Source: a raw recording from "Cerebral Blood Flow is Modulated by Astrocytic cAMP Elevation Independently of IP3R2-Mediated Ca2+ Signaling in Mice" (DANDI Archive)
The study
Astrocytes wrap the brain's blood vessels. The authors ask whether raising astrocyte cAMP changes vessel diameter, and whether this needs calcium release through IP3R2. bPAC, a bacterial enzyme that makes cAMP under blue light, is expressed in mouse cortical astrocytes by AAV. Control mice, IP3R2 knockouts, startle and whisker stimulation serve as comparisons.

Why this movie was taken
It is one of many recordings, not chosen for what it shows, and may be uneventful. Awake male bPAC mouse, 12 weeks; somatosensory cortex from above, one-photon macroscope. The metadata list an Itpr2 mutant strain, but the caption does not state the IP3R2 genotype, so it is unsure. Albumin-mScarlet labels plasma (vessels bright); astrocytes, cAMP and calcium are not shown. Left: fluorescence. Right: smoothed change from the first 14 s (grey none, white brighter, black dimmer; ±5%). Paired bright wall lines mean widening, paired dark lines narrowing, one of each movement. Blue light: 14.2-15.2 s; its camera leak can dim all vessels. Clip 0-89.4 s, 150 frames, about 0.6 s apart, each averaging 3 raw frames; an excerpt. Sideways shifts and broad brightness changes were corrected; slow even brightening may reflect background bleaching. Scale not recorded.

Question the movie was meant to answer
Does the diameter of surface vessels change after the blue-light pulse, and if so in which vessels, in which direction and when?

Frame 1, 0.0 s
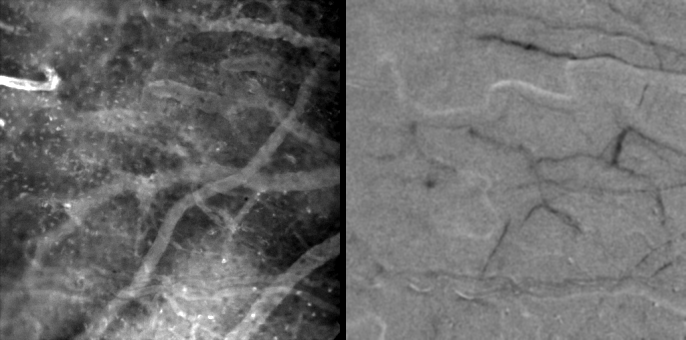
The pial network on the surface of somatosensory cortex carries blood to and from the tissue, and albumin-mScarlet in the plasma makes each lumen bright. The long, smooth vessel running obliquely over a broader branching one is probably an artery, since pial arteries often pass over veins, but nothing here labels vessel type. From other work, smooth muscle contracting or relaxing around arteries and arterioles sets their calibre and so their blood flow, while thin-walled veins change more passively. Astrocytes, unseen here, lie beneath the pia and wrap penetrating vessels with their endfeet. The light pulse at 14.2 s should make these astrocytes produce cAMP, testing whether that signal reaches vascular muscle; whether this mouse has IP3R2 is unsure.

No stimulus has been given, yet the vessels already deviate from their average over the first 14 s. The presumed artery is about 1-3% narrower than that average: dark lines follow one wall of its lower stretch and the opposite wall around its bend. Its muscle therefore has slightly more tone than average, and spontaneous vasomotion is usual in awake mice. Dark lines also follow the upper vessel and the small branches beneath the crossing, while a winding vessel in the upper centre shows mainly one bright edge; calibre, blood content or local movement could explain these. Resting tone is therefore not perfectly still, and later responses must exceed this fluctuation.

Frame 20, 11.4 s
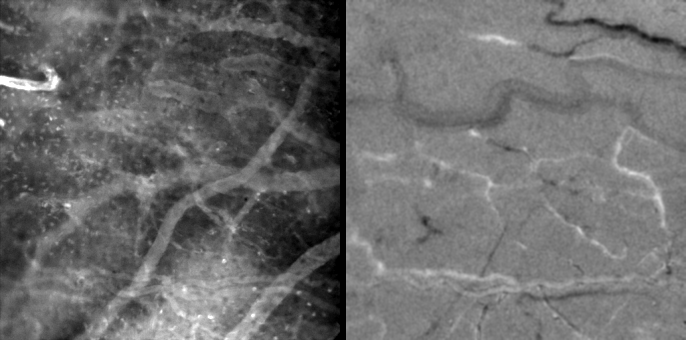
The presumed artery already dilates and relaxes back by itself before any light pulse. Paired bright walls appear at 3.0-3.6 s and again between 6.6 and 9.0 s, when its lower stretch is about 8-9% wider than in the lull at 4.8 s, and both episodes have passed by 11.4 s. The broad veins do not widen with it, so muscle relaxing in an artery explains this better than focus or movement. Spontaneous vasomotion would do this, and so would small body movements: in awake mice, running dilates pial arteries quickly and by about a fifth [PMC4181491]. Any cAMP response must therefore exceed dilations that come without it.

Several small vessels meanwhile swing between more and less plasma signal. The winding vessel's main course is dim at 6.0 s, nearly neutral at 7.8 s, bright at 9.6 s and dim at 11.4 s. Because its whole width changes, sideways movement explains it poorly, and neighbours often have the opposite sign, such as the bright upper segment at 6.0 s, which argues against field-wide brightness or focus changes. Probably the mix of red cells and plasma varies, since red cells displace labelled plasma; changing calibre could contribute but cannot be separated here.

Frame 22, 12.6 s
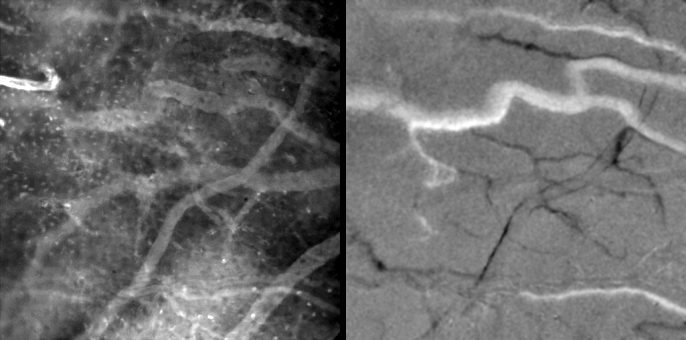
Plasma signal surges through the winding vessel and its connected branches before any blue light, so astrocyte cAMP from bPAC cannot be the cause. The main course is still mildly dim at 12.0 s, yet by 12.6 s its whole width is bright, continuing into a side branch above and a fine one below. The uppermost vessel also switches from dark to bright. A plasma-rich, red-cell-poor stretch of blood entering these connected lumens would probably explain this better than dilation, which should brighten mainly the two walls. Some widening could be hidden beneath it.

The presumed artery narrows by about 5% in its lower stretch between 11.4 and 12.6 s, completing its return from the earlier dilations. Its lower stretch shows mainly one dark wall and its bend the opposite one, because it widens and narrows mostly by moving one wall of each stretch. Arterial muscle has regained its tone just before the pulse. Many fine central vessels dim too, including some bright at 11.4 s, suggesting more red cells or slight narrowing. Spontaneous shifts can therefore be large and regional, and one bright frame after the pulse would not count as a cAMP response.

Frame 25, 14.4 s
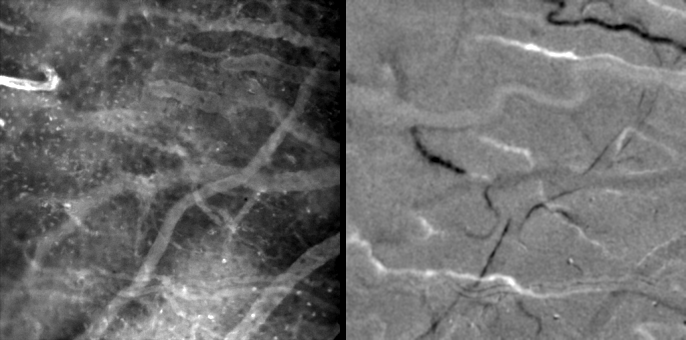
The cortical circulation keeps redistributing plasma and red cells as the light pulse begins, and nearly all of this starts beforehand, so bPAC cannot have triggered it. The surge in the winding vessel fades steadily from 13.2 s and is faint by 14.4 s, while its fine lower branch has gone from bright to dark by 13.8 s. The small vessel just above flips from dark to bright over the same interval. In the long lower vessel, plasma signal is raised only upstream or downstream of a still-dim stretch at 13.8 s, then extends along it by 14.4 s, as a passing plasma-rich stretch would probably do, though sampling is too slow to prove flow direction.

The broad vessel beneath the crossing dims slightly across its width at 14.4 s; camera leak could contribute, but other vessels stay bright. The presumed artery holds the calibre it reached at 12.6 s, with its dark lines on one wall below the bend and the opposite wall around it, so its muscle keeps steady tone as the light arrives. cAMP has had at most a fraction of a second to build up, so this is still baseline.

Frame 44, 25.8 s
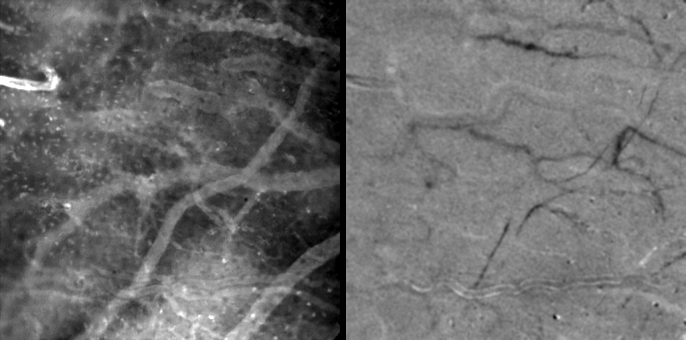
The cortical circulation shows no early diameter response to the pulse: the presumed artery keeps nearly the calibre it had just before, and red cells and plasma keep redistributing. Its faint dark wall segments, on opposite walls below and around the bend, mark this resting calibre, which lies below a 14 s average raised by the earlier spontaneous dilations; they are not a narrowing caused by light. Only at 22.8-24.0 s does the artery widen briefly, by about 3-6%, less than before the pulse, and it is back by 24.6 s. If cAMP rose, it has not visibly shifted arterial tone.

The winding vessel fills with plasma signal across its width again at 16.2 s, then falls below baseline by 20.4 s. It had surged similarly at 12.6 s, so bPAC need not be the cause. The central branch still flips sign between neighbouring moments. By 22.2-25.8 s large surges are rarer, perhaps because haematocrit is steadier, or by chance. The thin lower vessel shows fine bright lines at 22.2 and 25.8 s, largely gone at 24.0 s, so sustained widening there is unproven.

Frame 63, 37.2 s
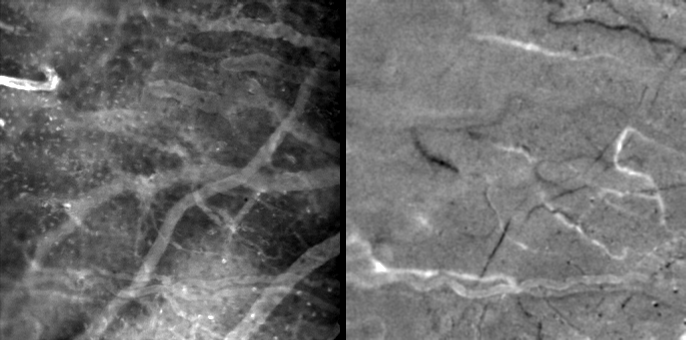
The presumed artery dilates clearly for the first time since the pulse, and only briefly. It begins to widen at 33.0 s, reaches about 16% above its resting calibre in the lower stretch at 34.2-34.8 s with bright lines on both walls, the short side branch at its bend brightening too, and is back at rest by 36.6-37.2 s. The veins do not widen. One wall moves most, but a displacement would not enlarge the lumen, so arterial muscle has relaxed along a long stretch. The onset, about 19 s after the pulse, is accompanied by a very small tissue shift, as when a mouse moves. Similar, smaller dilations came before the light, so vasomotion or arousal suffices and a lasting cAMP-driven dilation is not supported.

The red cell and plasma mix keeps changing elsewhere. The winding vessel fills weakly at 27.6 s and strongly at 35.4 s, about a second after the artery's peak, across its whole width and both branches, then empties by 37.2 s. More arterial inflow may have altered the blood it carries, but comparable surges preceded the pulse, so astrocyte signalling is not needed. My suggestion that surges had become rarer reflected chance. The lower vessels and small hairpin branch also swing from dim to bright.

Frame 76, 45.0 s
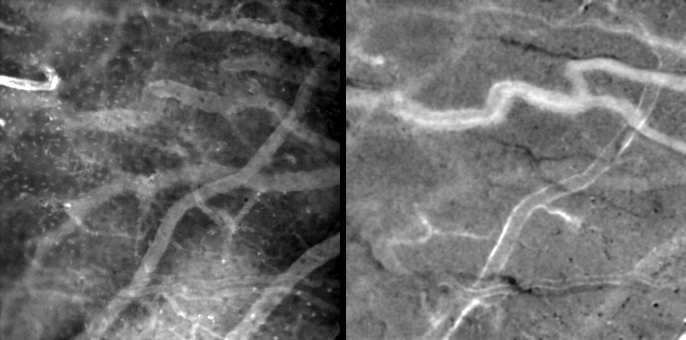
The oblique, presumed artery now widens, the clearest diameter change so far. From 37.2 to 42.6 s it stays at its resting calibre, but at 43.8 s bright lines edge it, and by 44.4 s they run in pairs along most of its length, with the lower stretch about 19% wider than at rest; by 45.0 s this is already easing. Movement would brighten one wall and darken the other, and the veins do not widen, so arterial muscle has probably relaxed. The small branch at its bend also brightens, in step with the artery, and probably dilates too. This starts about 29 s after the pulse and develops within roughly a second. Delayed astrocyte cAMP signalling could contribute, but similar episodes occurred before the light, so spontaneous vasomotion or arousal fits at least as well; duration is still unknown.

The winding vessel still alternates between bright and dim. When dim, a darker stream from its side branch continues along one margin without mixing, as where venous tributaries join. It is therefore probably a vein, its surges reflecting variable tributary blood rather than flow dividing at arterial branch points.

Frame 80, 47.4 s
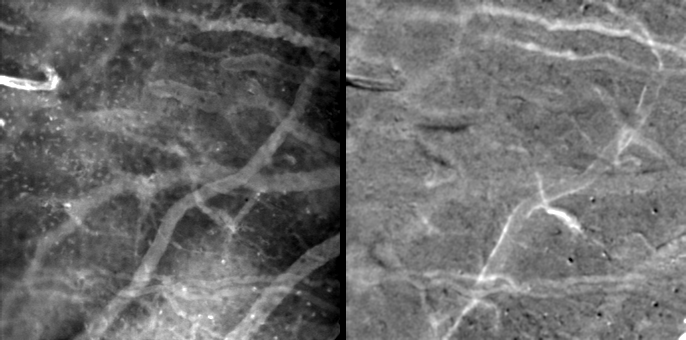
The presumed artery only partly holds its widening, so this relaxation of arterial muscle is already uneven rather than building. The lower stretch eases to about 10% above rest by 46.2 s, then widens again to about 13% at 47.4 s, while the upper stretch stays near 8%. One wall of each stretch does most of the moving, which is why its bright line dominates. Two vessels lie side by side at the bend and behave differently. The artery's short side branch stays bright throughout, as it should if it dilates with its parent. A fine vessel that crosses the artery fills with plasma at 46.8-47.4 s, drawing a thin bright line on both sides of it. Cause remains open: delayed cAMP signalling, vasomotion or arousal.

The winding vessel's surge collapses between 46.2 and 46.8 s. A dark, probably red-cell-rich tributary then appears beside it, with a dark stream along the adjoining margin, supporting the venous reading. The uppermost vessels flip from dark to bright by 47.4 s, again probably haematocrit.

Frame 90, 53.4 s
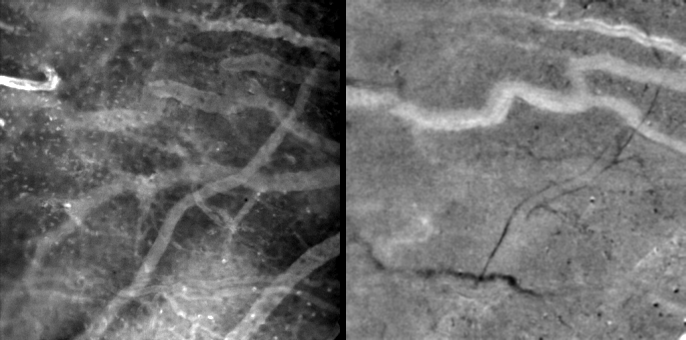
The presumed artery loses its widening and returns to its resting calibre, so the relaxation was brief. Its lower stretch still has a bright wall and a slightly raised lumen at 48.6-49.2 s, is only about 4% above rest by 50.4 s, and regains its dark wall lines from 51.6 s. By 53.4 s these lie on both walls around the bend and in the upper stretch, and the calibre matches that after the pulse and between earlier dilations. Arterial muscle has therefore regained its usual tone rather than over-contracting. The dilation lasted about 8 s, which suits spontaneous vasomotion or a brief arousal better than a sustained cAMP effect, though a delayed, transient effect cannot be ruled out.

The short side branch at the bend fades with its parent artery, while the fine crossing vessel beside it keeps changing plasma content, brightening in patches at 52.2 s.

The winding vessel again carries a dark stream along one margin, fed by its dark side branch at 52.2 s, before filling across its width by 53.4 s. This strengthens the venous, variable-haematocrit reading.

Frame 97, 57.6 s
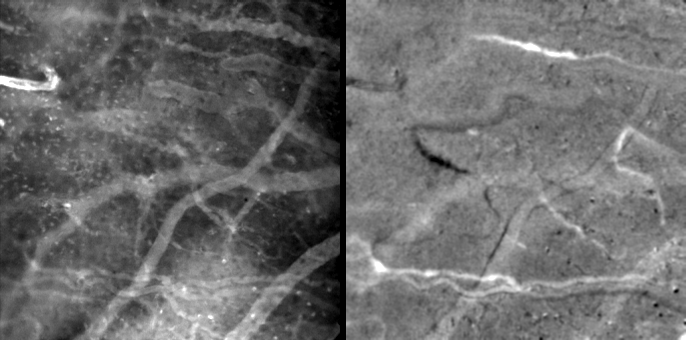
The presumed artery does not dilate again and keeps its resting calibre, changing by no more than about 2% from 53.4 to 57.6 s. The steady dark line on one wall of its lower stretch marks this resting state against a 14 s average that included dilations, because this stretch changes width mainly at that wall. Arterial muscle is holding its usual tone, and no sustained cAMP effect is visible.

Smaller vessels keep exchanging plasma-rich and red-cell-rich blood. The winding vessel stays filled to 56.4 s; its side branch then darkens and sends a dark stream along the adjoining margin at 57.0-57.6 s, again suggesting poorly mixed tributary flow into a vein. The fine vessel crossing the artery's bend turns from dark at 56.4 s to bright by 57.0 s, which looks more like plasma filling than dilation.

A similar combination appears at 54.6 and 57.6 s: bright upper and lower vessels with a dark tributary. A shared rhythm, such as breathing or pulsation, might coordinate them, but two occurrences cannot establish it.

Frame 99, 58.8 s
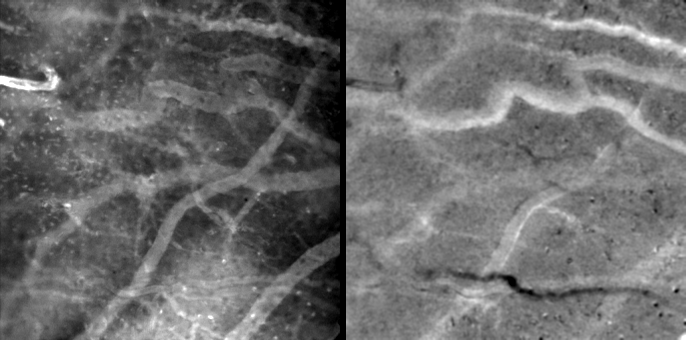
Blood of changing composition passes quickly through the smaller vessels, and the thin lower vessel now gives a hint of flow direction. It is plasma-bright at 57.6 s. A dark, probably red-cell-rich stretch appears at its far end by 58.2 s, then occupies its middle and opposite half by 58.8 s as the starting end recovers. One passing bolus fits this order, although 0.6 s sampling cannot exclude separate events. The tributary of the winding vessel loses its dark signal by 58.2 s, and that vessel fills across its width by 58.8 s, again like tributary-driven venous filling.

The presumed artery dilates slightly: its dark wall persists at 58.2 s, but by 58.8 s that line has gone, the opposite wall is bright, and the lumen is about 5-8% wider than at rest. The bright line continues into the short side branch at the bend, which brightens in step, so a small shared relaxation of arterial muscle is likely. It is much weaker than the episode at 44.4 s and no larger than those before the pulse, so no sustained cAMP response is visible.

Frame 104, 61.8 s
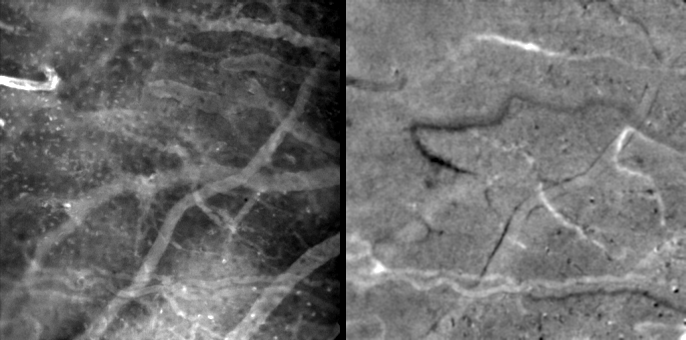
The tributary of the winding vessel delivers another pulse of dark, probably red-cell-rich blood, and this one shows its route. The winding vessel dims at 59.4 s and refills across its width by 60.0 s. At 61.2 s the tributary darkens and a dark stream hugs the adjoining margin while the rest stays bright; by 61.8 s most of the width is dim. This supports flow from the junction past the bends in a vein where streams mix poorly.

The presumed artery ends its slight dilation: the bright wall of 58.8 s fades, and by 60.6 s the lumen is back at its resting calibre, with the familiar dark line mainly on one wall. A fine vessel at its bend brightens anyway, in line with one on the artery's other side. It crosses the artery and fills independently of it, unlike the short side branch.

The thin lower vessel darkens again in one half at 61.2 s without passing onward, so its inferred flow direction is unconfirmed. No sustained cAMP response appears.

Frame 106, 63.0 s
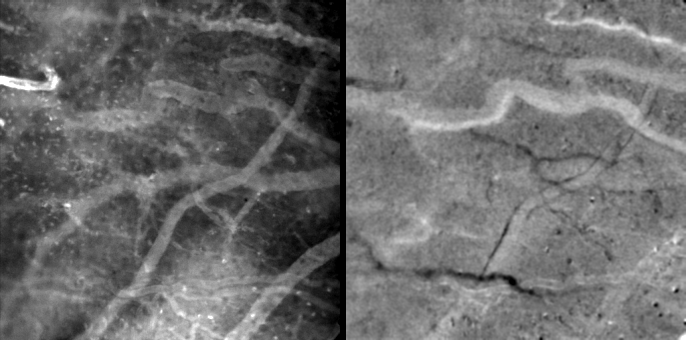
Blood of alternating composition moves through the thin lower vessel, this time in an order that supports a flow direction. Plasma signal is raised from its outer end to beyond the presumed artery at 61.8 s. By 62.4 s the bright stretch lies on the artery's other side, toward the broad lower vein-like vessel, and by 63.0 s a dark, probably red-cell-rich stretch fills the part it left. Two successive boluses travelling that way fit well, although sampling remains coarse.

The winding vessel's dark tributary fades by 62.4 s, and the main vessel fills across its width by 63.0 s, again fitting tributary-driven venous mixing. The hairpin branch and the fine vessel crossing the artery's bend lose their brightness within one frame, so plasma passage explains them better than dilation.

The presumed artery stays at its resting calibre, marked by the dark line along one wall of its lower stretch; the darker lines higher up include fine crossing vessels and no further narrowing. No sustained cAMP response is visible.

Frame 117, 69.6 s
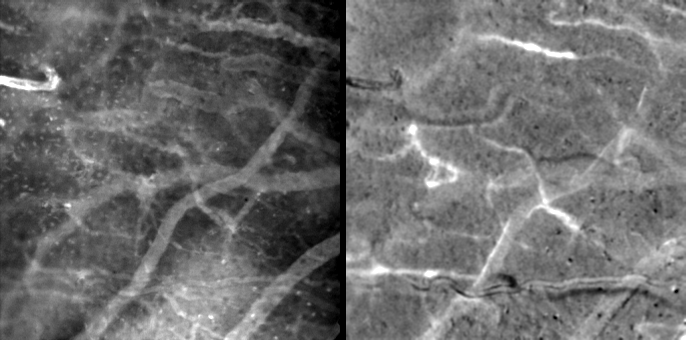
The presumed artery relaxes again, about 54 s after the pulse. It keeps its resting calibre to 67.8 s, begins to widen at 68.4 s, and by 69.6 s its lower stretch is about 10% wider, with a bright wall, a raised lumen and a thin bright line higher up. The short side branch at its bend brightens with it. One wall moves most, but the lumen itself enlarges. The lower vessel shows adjacent bright and dark lines as the tissue shifts very slightly, so the mouse may have moved. As at 44.4 s, vasomotion or arousal fits; a late cAMP effect remains unproven.

The winding vessel's tributary is dark at 64.2 and 67.2 s while fine central branches are bright, much as at 54.6 and 57.6 s. This spacing of about 3 s strengthens a shared rhythm, though slow sampling may alias its period. By 68.4 s the tributary and its small loop instead fill with plasma and stay bright, yet the main vessel dims by 69.6 s, so the tributary cannot alone set its filling.

In the thin lower vessel, bright then dark stretches move inward again from 67.2 to 69.6 s, supporting the inferred direction.

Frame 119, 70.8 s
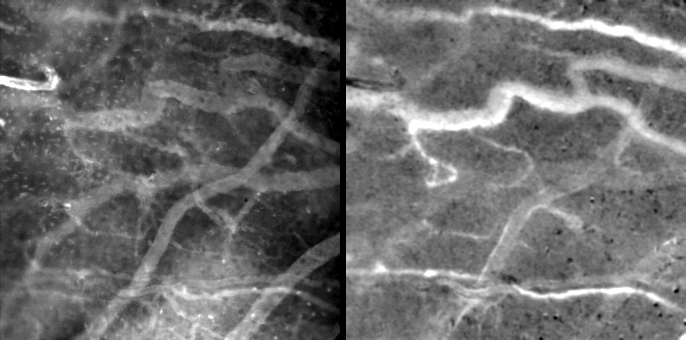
The tributary of the winding vein delivers plasma-rich blood, and the streaming pattern seen earlier now appears in reverse. At 69.6 s a dark, probably red-cell-rich stream still runs beside the tributary's margin, with a thin bright edge beneath it. By 70.2 s a bright stream hugs that margin from the junction past the bend, and by 70.8 s plasma signal fills the whole width. Poor mixing after the junction explains the first step. Because the vein also brightens upstream of the junction, other inflow must contribute, and the dim vein at 69.6 s may partly reflect transit delay.

In the thin lower vessel, a bright stretch advances from beside the presumed artery through the middle to the far end, replacing dark blood and again supporting the inferred direction.

The artery reaches the peak of this dilation at 70.2 s, about 12% above rest in its lower stretch and 8-11% higher up, with its edges brightening more evenly, and is starting to ease by 70.8 s. Arterial muscle has therefore relaxed along a long stretch, by about as much as before the pulse. Lasting dilation, or any link to cAMP, remains unproven.

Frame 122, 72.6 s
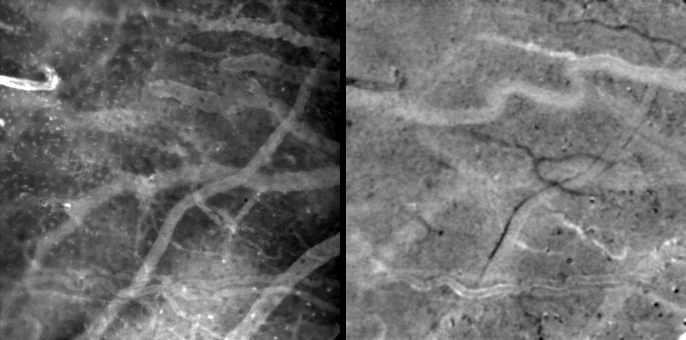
The presumed artery's relaxation does not last: its muscle regains tone within about two seconds. The lower stretch is still 10% above rest at 70.8 s, only about 4% above it at 71.4 s, and by 72.6 s is at its resting calibre, with the usual dark line on one wall. The upper stretch narrows in parallel, so this is a change of calibre along the vessel rather than a stream of different blood beside one wall. The dilation lasted about 3-4 s. No sustained cAMP response is visible. The fine central branches that cross the artery darken from 71.4 s, probably as red-cell-rich blood fills them.

The winding vein's tributary and loop lose plasma signal by 71.4 s while the vein stays full, then the vein fades through 72.6 s. This order supports the suspected transit delay.

In the thin lower vessel, the plasma-rich stretch clears from its outer end inward, but its inner end stays near the oblique crossing. Two joining or separate vessels may lie there, so my single travelling bolus is less secure.

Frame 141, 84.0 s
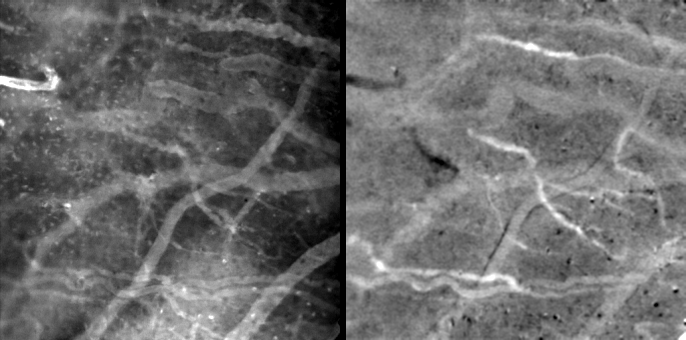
The presumed artery neither dilates clearly nor narrows further up to 84 s, about 70 s after the pulse, so no sustained, cAMP-driven change in calibre is visible. Its lumen stays within about 3% of its resting calibre throughout, the same as in the first seconds after the pulse. The dark wall of its lower stretch marks that resting state, while its slightly raised lumen fits slow brightening rather than dilation. Meanwhile the fine central branch crossing its bend turns from dark at 74.4 s to bright at 78.0 s, dark at 82.2 s and bright again at 84.0 s. It fills continuously on both sides of the artery, supporting a crossing vessel whose blood changes independently of arterial tone.

The winding vein peaks at 76.2 s, then carries a dark margin while its tributary is dark at 78.0-80.4 s, again fitting poor mixing. Near the thin lower vessel's outer end, a small branch brightens before that vessel does, at 76.2 and 82.2 s, suggesting plasma-rich blood passes between them. Similar vessel patterns recur at 78.0 and 84.0 s, compatible with a shared rhythm, although sparse sampling may disguise its period.

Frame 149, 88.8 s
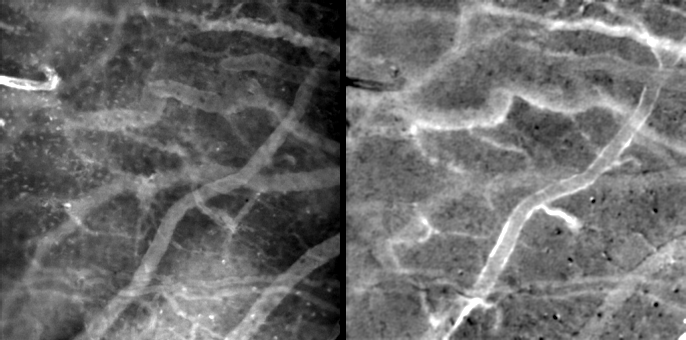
The presumed artery dilates, in the strongest calibre change of the recording, probably because its muscle relaxes along a long stretch. Its dark wall persists to 87.0 s. By 88.2 s bright lines flank both sides, and by 88.8 s they are sharper from the lower stretch past the bend and upward, with a raised lumen about 22% wider than at rest below the bend and 15% above it. Movement alone should give opposite signs on the two walls, and the veins do not widen. Wall lines also brighten in the uppermost vessel near the artery's upper end, so connected arteries may share the response.

The onset, about 73 s after the pulse and within roughly a second, resembles that at 43.8 s. The lower vessels show adjacent bright and dark lines at 88.2 s, suggesting slight brain movement, so the mouse may have moved or become aroused; in awake mice, running dilates pial arteries by about a fifth [PMC4181491]. Delayed cAMP signalling is unproven, and duration is unknown.

The short side branch at the bend brightens with the artery, as in its earlier dilations, so it probably dilates with its parent. Elsewhere, tributary and lower vessels keep exchanging blood composition.

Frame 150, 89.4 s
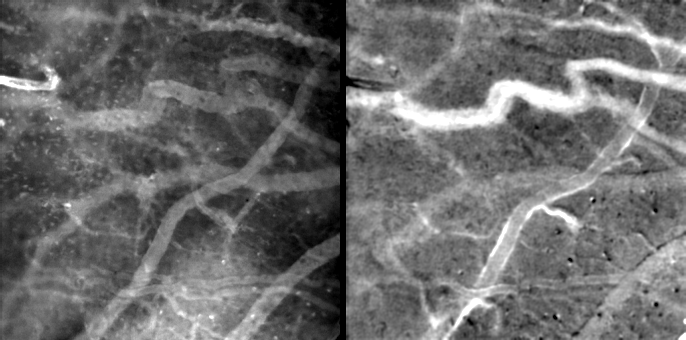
The presumed artery still holds its dilation as the recording ends, though slightly less firmly: bright lines remain on both walls through the lower stretch and bend, while the upper stretch now has mainly one bright wall and a less raised lumen. Its short side branch stays bright while fine central vessels fade, so shared relaxation of arterial muscle is plausible there. Bright edges also persist where the artery meets the uppermost vessel. The full duration is unseen, so this may be another brief episode like that at 45 s. Vasomotion or arousal remains sufficient to explain it, with late cAMP action unproven. Nothing sustained followed the pulse.

The winding vein fills in two steps. At 88.8 s its tributary is near baseline and a plasma-rich stream hugs the margin opposite the junction, presumably fed by the other inflow; by 89.4 s the tributary brightens and the vein fills across its width. This again supports poor mixing of two inflows, rather than venous dilation.

